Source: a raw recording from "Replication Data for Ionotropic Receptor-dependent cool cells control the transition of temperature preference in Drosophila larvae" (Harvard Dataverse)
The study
The authors ask how temperature preference is controlled in Drosophila larvae of different ages, and examine the dorsal organ cool cells (DOCCs), three sensory neurons per side, each with a cell body and a "dendrite bulb".

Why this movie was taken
It is one of 21 calcium recordings made to compare DOCC activity at 72 and 120 h after egg laying during temperature cycles. This larva is 72 h old (early third instar), live, held in PBS between slide and coverslip, head in view. Ir21a-Gal4;UAS-GCaMP6m labels DOCCs; grey is GCaMP6m fluorescence (brighter when calcium rises) plus background, probably autofluorescence. No labels identify individual spots, and not all DOCCs need be in view. Each frame is a maximum projection of a confocal z-stack: 86 frames, 2.47 s apart, 0-209.5 s, 0.298 µm/pixel. Nominal protocol: about 26 °C for 30 s, then cooling towards 14 °C at 30-60, 90-120 and 150-180 s (about frames 13-25, 37-50, 62-74), each followed by 30 s of rewarming. The actual temperature trace is unknown and may be offset by several seconds. Images are slightly blurred, with fixed contrast and no motion correction; movement or focus shifts can also change brightness.

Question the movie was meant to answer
Does fluorescence in the labelled neurons change during the temperature cycles, and if so when, where and how much?

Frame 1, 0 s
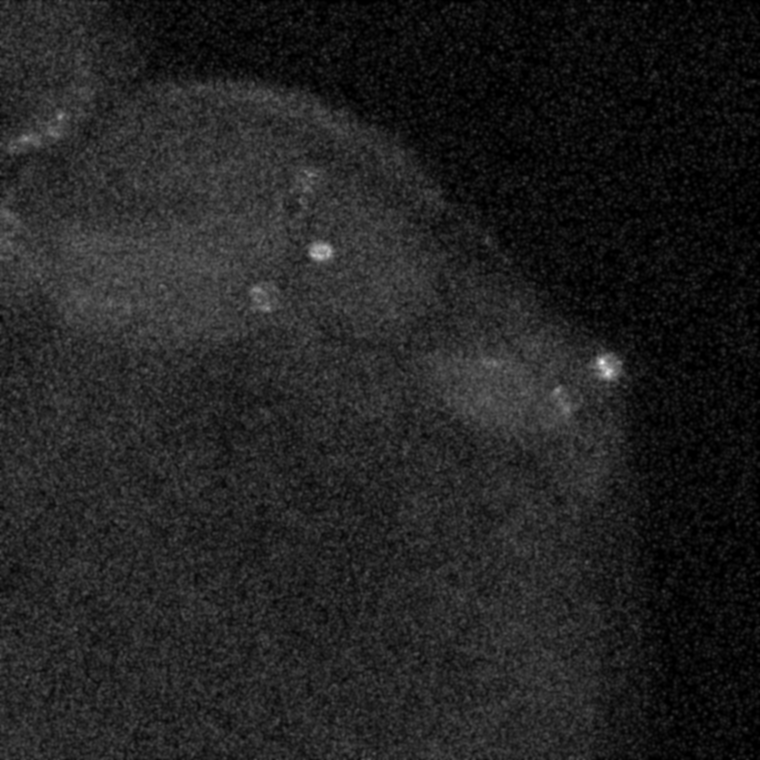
The dorsal organ cool cells sense falling temperature at the tip of the larval head. Each neuron sends a dendrite toward the dorsal organ, where it ends in a swollen bulb holding the transduction receptors, and its axon carries the signal to the brain. In other work, cooling raises calcium in these cells through the ionotropic receptors Ir21a, Ir25a and Ir93a, and warming lowers it (PMC4851551, PMC5052030). GCaMP6m makes that calcium visible, and the coming cycles will test how strongly a 72 h larva's cells respond, and whether they do so each time.

The larva is now in its nominal warm period, so calcium should be low and the cells themselves are barely visible. In sister recordings the dendrite bulbs lie tens of micrometres behind the head tip; here that place is an oval glow with only a faint fleck inside, a provisional baseline. The conspicuous spots are probably something else. The clustered spot at the tip, the small rod beside it and the ring-like spots farther back are round and send out no dendrite or axon, unlike labelled cool cells. They fit the cuticle of external sense organs, which autofluoresces beside these cells in other work (PMC5052030). The diffuse glow is probably tissue autofluorescence.

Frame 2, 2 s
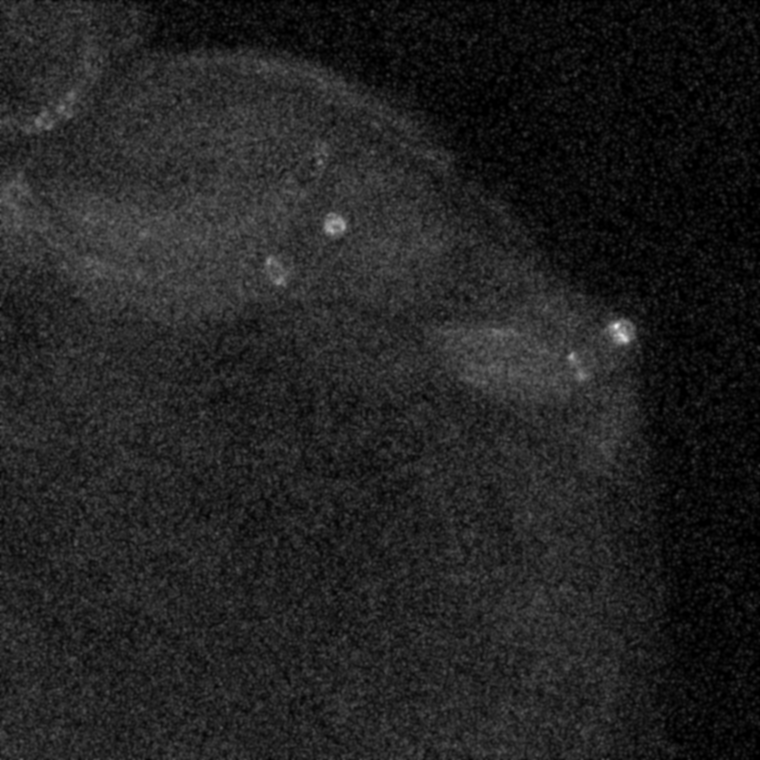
The larva moves its head within the mount, and the cool cells show no clear calcium response. This is expected in the nominal warm period, when there should be no cooling to drive the Ir21a-dependent input: inside the oval glow behind the tip, where the dendrite bulbs should lie, only faint flecks are visible. The ring-like spots and the tip cluster, probably cuticular sense organs, all shift in the same direction, the tip by about 11 µm and the rings by about 9 µm, so the whole head is carried along while tilting or flexing a little. Body-wall or head muscle contraction is the likely cause, though passive slipping could contribute.

The brighter ring goes from a flattened oval to a rounder ring, while the fainter one looks narrower. Both probably tilted or moved during the z-stack rather than changing shape. A ring with a dim centre fits a sensillum's cuticular rim. The rod beside the tip looks slightly crisper, which a focus change explains best.

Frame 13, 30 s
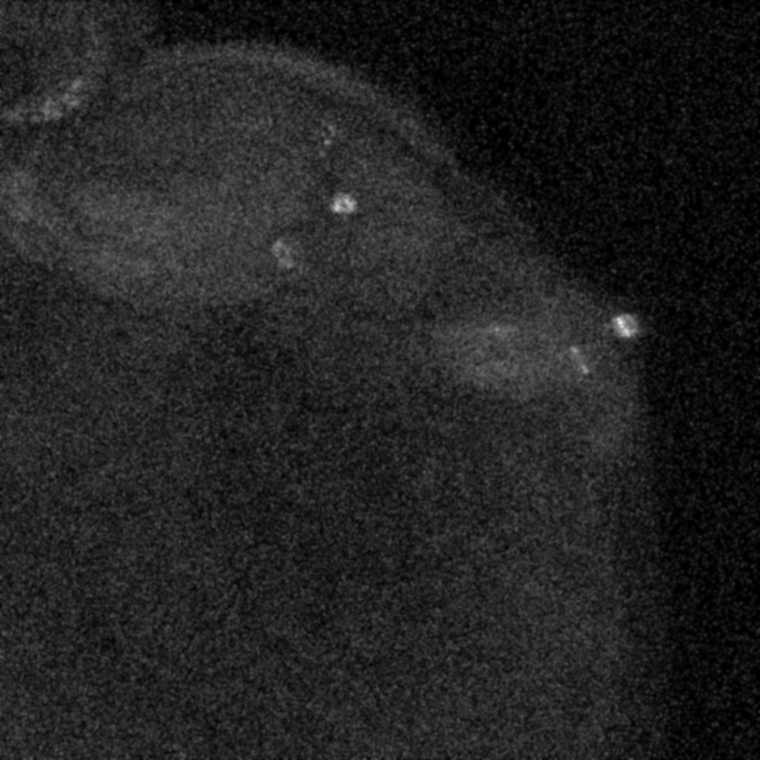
The cool cells remain near baseline through the rest of the nominal warm period: the flecks inside the oval glow, where the dendrite bulbs should lie, stay faint and show no steady rise. Without cooling there should be little Ir21a-dependent drive. The nominal cooling is only just starting, so this frame cannot yet test the response, but the interval gives a better baseline than the first frame did. The ring-like spots and the tip cluster, probably cuticular sense organs, also hold their level, so they can serve as a reference for focus.

The head moves mainly within the first five seconds, then only jitters by up to about 4 µm. This time the rings travel farther than the tip, about 7 µm against 2 µm, while the distance between them hardly changes, so the tissue probably pivots near its tip. The faint third patch keeps its place beside the two clearer rings. The rod beside the tip alternates between paired spots and a short rod, probably as tilt or focus changes.

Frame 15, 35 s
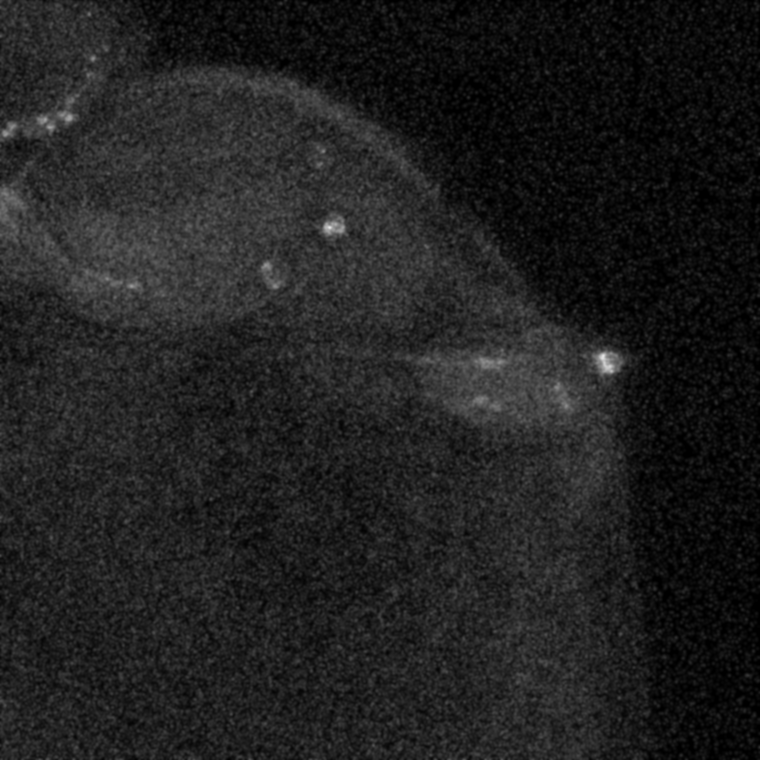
The cool cells give the first hint of a calcium rise, about five seconds into nominal cooling. Two flecks inside the oval glow behind the tip brighten together at 35 s, to nearly twice their warm level or more, and a thin process becomes visible trailing rearward from one of them. Paired compact endings on thin processes fit dendrite bulbs on their dendrites. Cooling is expected to depolarise exactly this compartment, where Ir21a, Ir25a and Ir93a act (PMC5052030). The signal is still faint, so one frame cannot settle it.

Focus could contribute, because a granular row at the rear tissue edge and a line near it also sharpen. The ring-like spots and tip cluster show no gain, as expected if they are cuticle rather than neurons.

The head moves in sequence: the tip shifts first by about 6 µm while the rings stay almost still, then the rings follow and the whole head travels the same way. Tip-first motion fits active flexing by head muscles, although thermal movement of the mount could contribute to the later shift.

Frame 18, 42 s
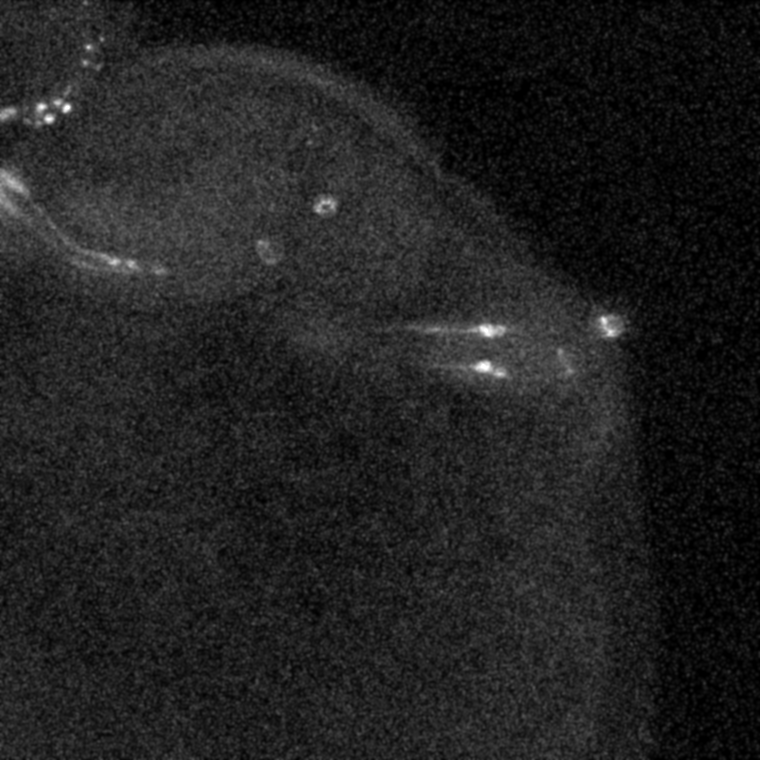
Calcium rises steeply in the cool cells' dendrite bulbs, about ten seconds into nominal cooling. Both bulbs brighten step by step from 37 to 42 s, reaching several times their warm level. A smaller bead appears just in front of the swelling and a thin dendrite trails behind it. That divided ending matches the cool cells of sister larvae and the anatomy seen by electron microscopy, a swollen inner dendrite followed by the folded bulb (PMC12169854). Ir21a-dependent current entering these endings probably drives the rise.

The oval tissue around the bulbs brightens only slightly and the tip cluster keeps its level, so the gain is local. The brightest ring-like spot even dims by about a third, and its faint neighbour nearly disappears. Some shift in depth is therefore real: the granular row and beaded line at the rear also sharpen, and focus may add to the bulbs' gain.

The head shifts briefly back and sideways, then swings the other way, with little change in the distance from rings to tip.

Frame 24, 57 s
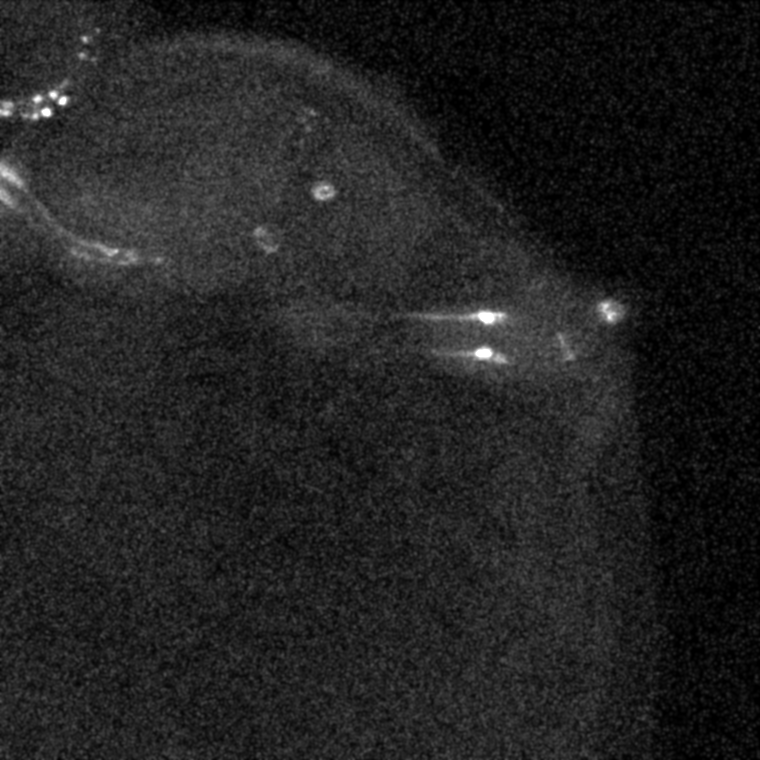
The cool cells hold high calcium in their dendrite bulbs through the rest of nominal cooling. Both bulbs climb until about 47 s, to at least seven times their warm level above local background, and then stay up; the display clips there, so the true peak is unknown. Their dendrites, which are not clipped, also reach a plateau, so the sustained signal is real. A diffuse patch comes up roughly 55-60 µm behind the bulbs, about as far back as the somata lie from their bulbs in a sister larva. It is probably the cool-cell bodies, blurred because they lie outside the imaged depth. Sustained Ir21a-dependent current during continued cooling explains bulbs, dendrites and patch together.

The tip cluster and ring-like spots show no cooling gain, as expected of cuticle. The granular row and beaded line at the rear remain bright too, so a depth shift contributes an unknown share.

The bulbs stay bright through a brief sideways jerk of the tip at 49 s and the slow sideways drift that follows, so movement does not explain them.

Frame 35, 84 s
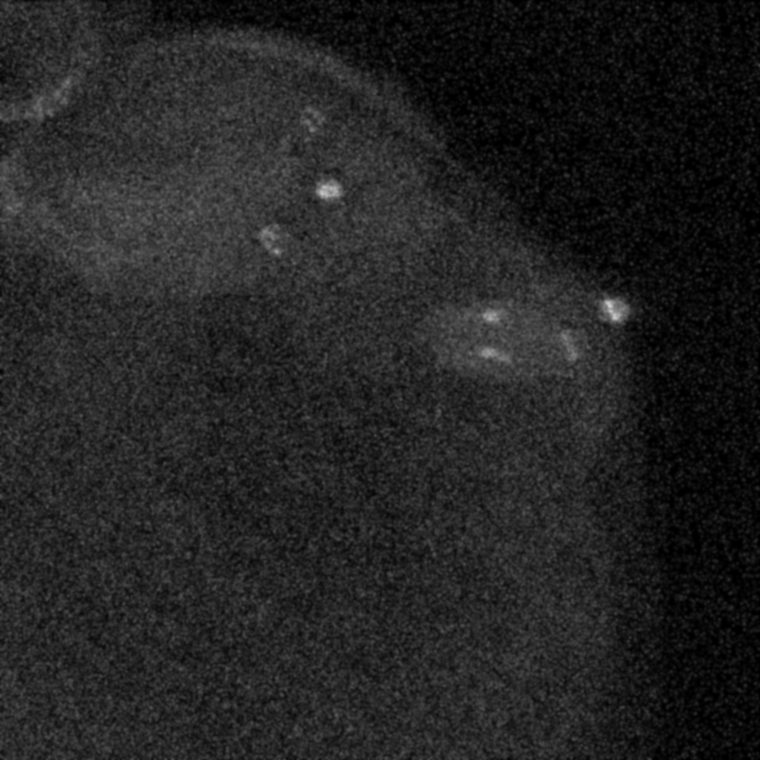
Calcium falls in the cool cells as the larva rewarms. The clipped area of the bulbs shrinks from about 64 s; both then dim together, to less than half of their clipped level by 84 s, as expected when warming shuts the Ir21a-dependent current. Dendrites and the diffuse patch behind them fade as well, the thin rear parts dropping out of sight first.

The rear beaded line and granular row also fade, so depth is changing again, but their time course differs. They are back near their warm level by 76-79 s, when the bulbs are still several times above baseline, and the bulbs go on dimming afterwards. Shared focus therefore cannot account for the whole fall.

The ring-like spots do the opposite. The brighter ring fills in and flattens, and its two neighbours become easier to see, while the tip cluster holds steady. Cuticular sense organs coming back into focus explain this better than calcium, which should not rise on warming.

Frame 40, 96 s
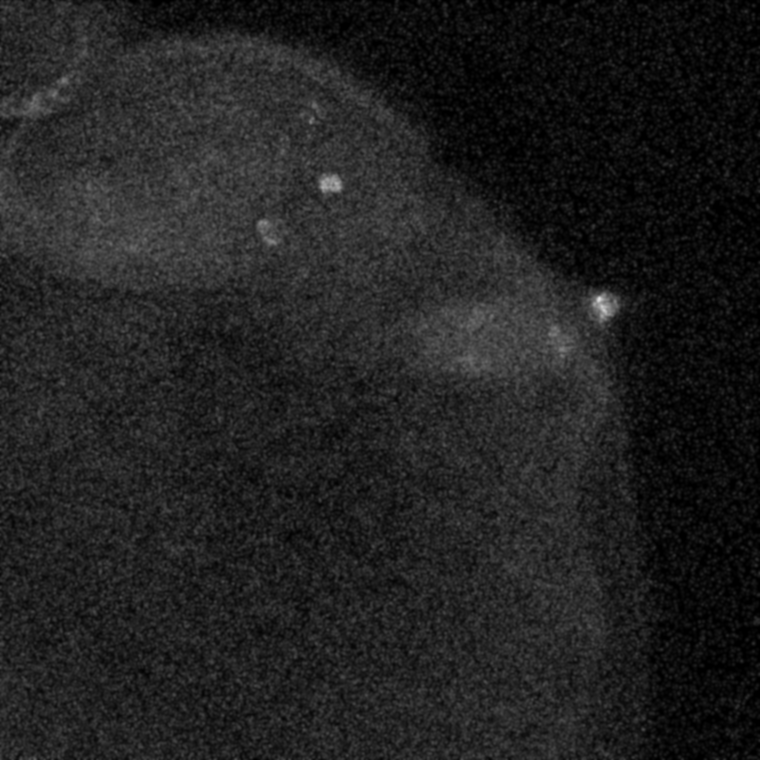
The cool cells finish returning to baseline between late rewarming and the first seconds of nominal second cooling. The dendrite bulbs fade steadily until 91-94 s, when they are only faint flecks, and are lost in the glow by 96 s. The oval tissue around them keeps its glow, and the rear granular row and line, already at their warm level, barely change. This last loss is therefore local to the bulbs and fits calcium clearing after warming. Only about six seconds of cooling could have passed, so the lack of a new rise says little; the real temperature probably lags the nominal switch.

The ring-like spots, probably cuticular sense organs, change only in outline, one neighbour breaking into specks and the other looking smaller by 96 s, which tilt explains.

Only at 96 s does the tip draw back toward the rings, by about 2 µm relative to them, as its cluster broadens and the adjacent rod blurs. This is probably a small muscle-driven retraction with tilt.

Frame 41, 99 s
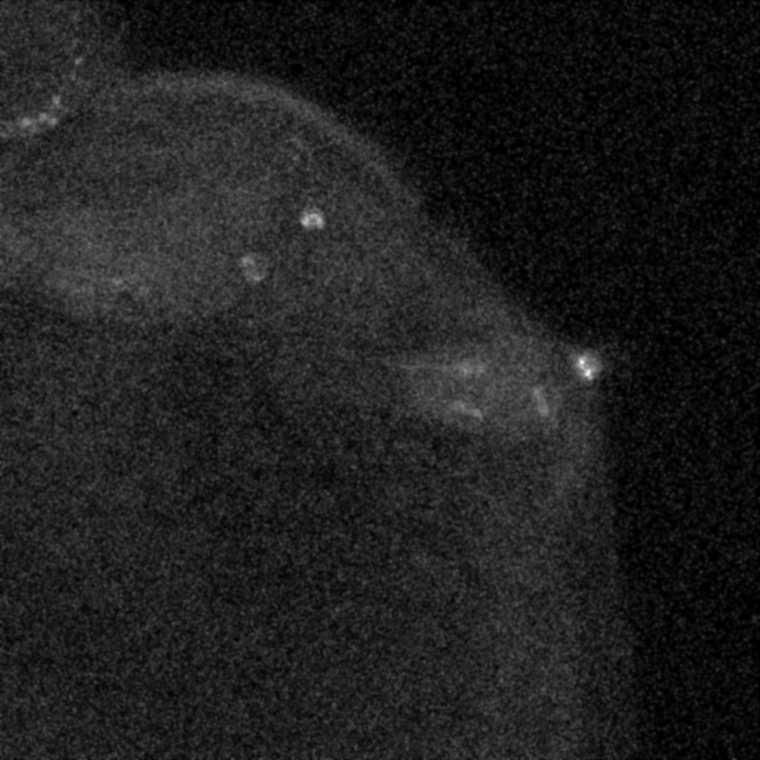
The larva swings its head sideways in a single fast movement, and its cool-cell bulbs begin to reappear. The tip travels about 19 µm and the ring-like spots about 12 µm, and the distance between them grows slightly, so the head is bending and re-extending after the small retraction at 96 s. Muscle contraction is the likely cause. It need not be a reaction to cold, since the head also moved while warm.

Both bulbs and the start of one dendrite become faintly visible inside the glow, about nine seconds into nominal cooling. An early calcium rise would come at about this time, but the rear granular row sharpens and the rod beside the tip becomes crisp in the same frame, so a return to focus during the swing could explain it equally well.

The tip cluster resolves into at least two bright points, and the two clearer rings show their dim centres better without clearly brightening. These look like parts of cuticular sense organs rather than dendrite endings or cell bodies.

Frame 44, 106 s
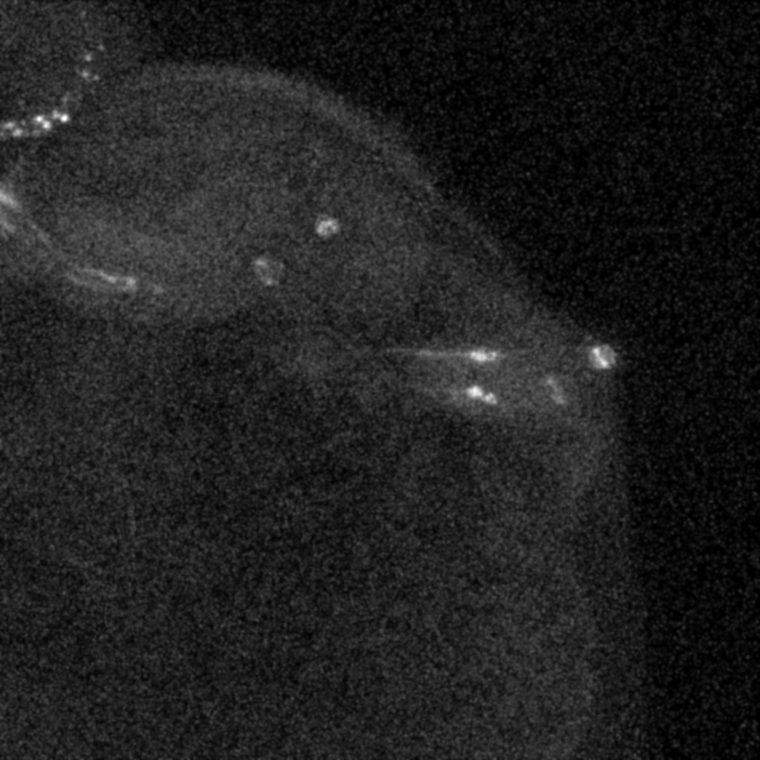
Calcium rises again in the cool cells' dendrite bulbs, about 16 s into nominal cooling. Both bulbs brighten step by step, roughly tripling or more between 99 and 106 s. Each regains its compact swelling with a smaller bead in front, and the dendrites reappear behind them. The response therefore repeats on the second cycle, though it comes several seconds later after the nominal switch than the first did. Slower cooling at the head or a less sensitive starting state could cause that delay.

The rear beaded line and granular row brighten alongside, so a thermal shift in depth again contributes an unknown share. The ring-like spots and tip cluster keep roughly their level, as reference structures that do not carry the calcium signal. Since the bulbs' gain continues well after the 99 s swing, that movement did not produce it.

The rings shift sideways first, by 101 s, then the head drifts forward by about 3 µm and partly back sideways, with the ring-to-tip distance nearly unchanged.

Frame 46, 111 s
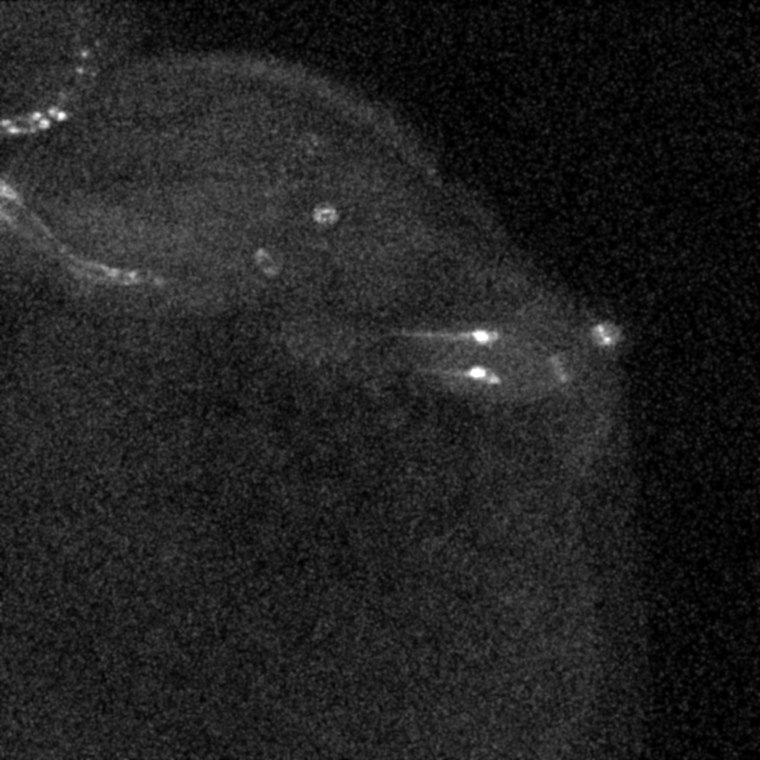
The cool cells' second calcium rise nears its plateau, about 21 s into the second nominal cooling. Both bulbs brighten by 108 s and again by 111 s, when their centres clip, and a diffuse patch is visible again well behind them, probably the out-of-focus cell bodies. The rear beaded line and granular row gain comparatively little over these frames, so the bulbs' rise is more than a shared return to focus. Calcium entering the dendritic endings, probably through Ir21a-dependent current, fits it best. Further gains may be hidden by the clipping.

The ring-like spots show clearer rims without a cooling gain, and a faint third one reappears, suggesting a depth change. Their indifference to the bulbs' response supports reading them as cuticular sense organs rather than cool-cell bodies.

The head swings steadily sideways, with the tip moving about twice as far as the rings and the rear line barely moving, so it is bending from behind.

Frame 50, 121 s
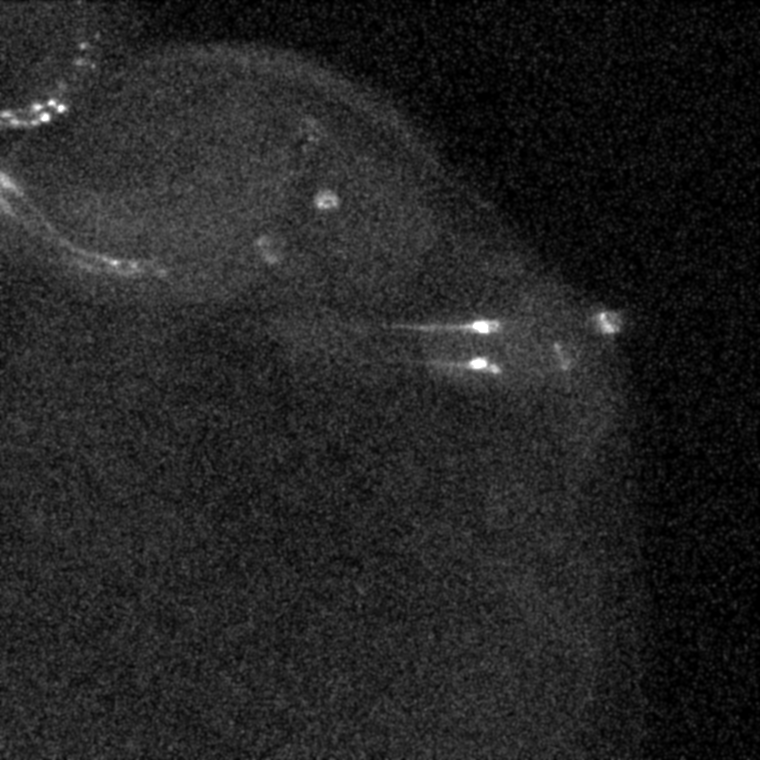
The cool cells keep their calcium high through the end of nominal cooling. Both dendrite bulbs hold the level they reached by about 113-118 s, with clipped centres. Their unclipped dendrites and the diffuse patch behind them also stay level, so the plateau is not only display saturation. As in the first cycle, the cells rise quickly and then signal steadily for as long as cooling lasts, which suits a sensor that must keep steering the larva while the temperature is falling.

The ring-like spots show no matching rise: the brightest keeps its ring, its fainter neighbour blurs into a patch, and the third only flickers. They are probably cuticle and carry no calcium signal. The rear granular row and line also remain bright, so part of the level may still reflect depth.

The head shifts sideways, mostly by 113 s, and then slows, suggesting a brief muscle action that settles. Bulbs, tip and rings move almost the same distance, so the head travels as one piece.

